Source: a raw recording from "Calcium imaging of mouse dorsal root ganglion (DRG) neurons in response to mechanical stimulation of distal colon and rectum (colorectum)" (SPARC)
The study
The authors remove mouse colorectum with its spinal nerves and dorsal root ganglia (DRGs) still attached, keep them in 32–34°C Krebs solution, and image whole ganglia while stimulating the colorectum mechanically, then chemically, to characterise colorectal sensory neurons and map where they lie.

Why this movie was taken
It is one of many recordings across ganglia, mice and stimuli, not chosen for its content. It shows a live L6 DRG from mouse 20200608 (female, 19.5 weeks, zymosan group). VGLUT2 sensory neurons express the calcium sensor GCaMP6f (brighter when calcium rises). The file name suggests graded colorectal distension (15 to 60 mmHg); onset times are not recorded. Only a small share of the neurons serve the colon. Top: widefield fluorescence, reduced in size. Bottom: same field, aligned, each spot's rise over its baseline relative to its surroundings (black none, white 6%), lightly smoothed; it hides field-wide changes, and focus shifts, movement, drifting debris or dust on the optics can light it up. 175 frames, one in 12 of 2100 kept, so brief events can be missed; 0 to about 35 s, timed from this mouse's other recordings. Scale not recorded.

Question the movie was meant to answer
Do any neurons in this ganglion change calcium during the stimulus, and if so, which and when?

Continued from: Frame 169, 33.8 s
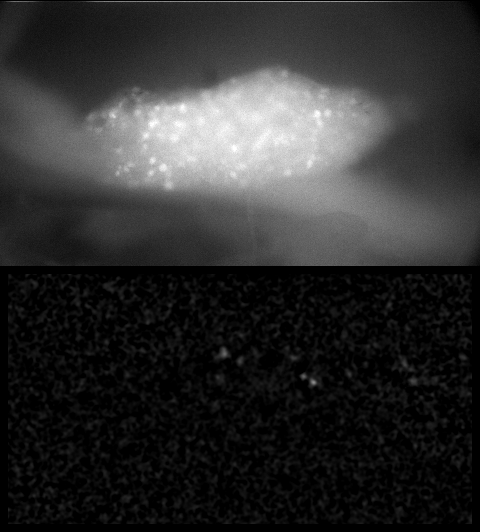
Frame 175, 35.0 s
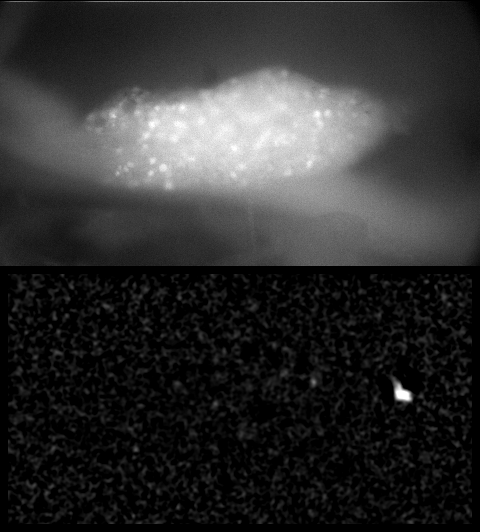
The ganglion has returned almost to its resting state, and no fifth wave of recruitment appears. The outermost margin soma fades steadily and is nearly lost in the noise by about 34.8–35.0 s, along with its neighbour. The outer member of the touching pair sinks away from 34.2 s. The one spot still visible to the end is the displaced one beside the pair, which hardly dims while true responders fade, so it is more probably slight movement of a bright cell than low-rate firing. The gradual, unequal losses elsewhere fit calcium clearance after spiking stops. The strand swings again from 34.2 s and flares strongly, with no matching rise in any of the established responders.

Taken together, about a dozen fixed somata, mostly near the margin opposite the nerve, raised calcium from about 6.6 s in four waves of roughly five seconds, many of them repeatedly. Regular onsets, shared endings and steady brightness in the other somata make stepped distension the best explanation, but without a pressure trace neither the cause nor the cells' colonic identity is proven.

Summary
L6 DRG neurons carry signals from the periphery to the spinal cord. In colorectal afferents, wall stretch should open mechanically gated channels; spikes reaching the soma then admit calcium, which GCaMP6f reports. The ganglion was quiet until about 6.6 s, when a deep soma responded. Others followed, mostly near the margin opposite the nerve, in four waves beginning near 6.6, 13, 19.5 and 26 s. Each lasted about five seconds and ended with several cells falling together, near 11.5, 18, 24.5 and 31.5 s. Within a wave some cells held their calcium and others declined, probably through sustained or adapting firing. By 35.0 s nearly all had faded, and no fifth wave came.

Published distension in this preparation uses four five-second steps at 15, 30, 45 and 60 mmHg (PMC6513768), which matches. The bright group near the margin holds three neighbouring cells, not one pair: the strongest cell of the first wave, its inner neighbour, and one between them that dominates the last two waves. The faint spot left at 35.0 s is none of these and is probably movement of a bright cell.

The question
Yes: about a dozen neurons changed calcium, from about 6.6 s. The best supported are those that return at one position in repeated waves: the deep first responder and the small spot toward the tapered end (all four), the inner neighbour (all four), the outermost margin soma and the cell between the former pair (from the second), and a midway soma (third and fourth). The third responder stayed raised from about 9 to 29 s. The signals are also present in the fluorescence itself, rising by about 4–14%, while somata that did not respond stayed steady as the waves ended, so movement or defocus does not explain them. A second probable distension recording from this ganglion, at another depth, shows waves at almost the same times; a mucosal-flow recording does not. Distension is therefore the likely cause, and colorectal origin is likely, but no pressure trace or tracer proves either. The exact count is uncertain because weak spots are affected by movement.

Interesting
1. Thresholds may differ. If pressure rose step by step, the midway soma needed the third step; it also joined only then in the second distension recording, so a high threshold is moderately supported. The outermost soma waited for the second wave here but answered the first there, so its threshold is not fixed. Logged pressure with steps in random order would separate threshold from sensitisation or adaptation. Rhythmic contraction is a weaker explanation for the waves, since the published bath contains nifedipine (PMC6513768).

2. The loose strand flared at the end of every wave, near 11.3, 18.1, 25 and 31 s, and at similar times in the second distension recording, although it also flared at other times. It may be tugged when the colorectum deflates. Confidence is moderate for the timing, low for the cause. Tracking the strand in all 2100 frames against logged pressure, with an unstimulated control, would test this.

3. Most strong signals lay near the margin opposite the nerve. In other work, high-threshold muscular afferents clustered in the caudal L6 ganglion while other classes were widespread (PMC6513768). Whether this margin is caudal is unknown, and better optical access there could give the same picture. Confidence is low from one ganglion; retrograde tracing from the colorectum with volumetric imaging could distinguish these.

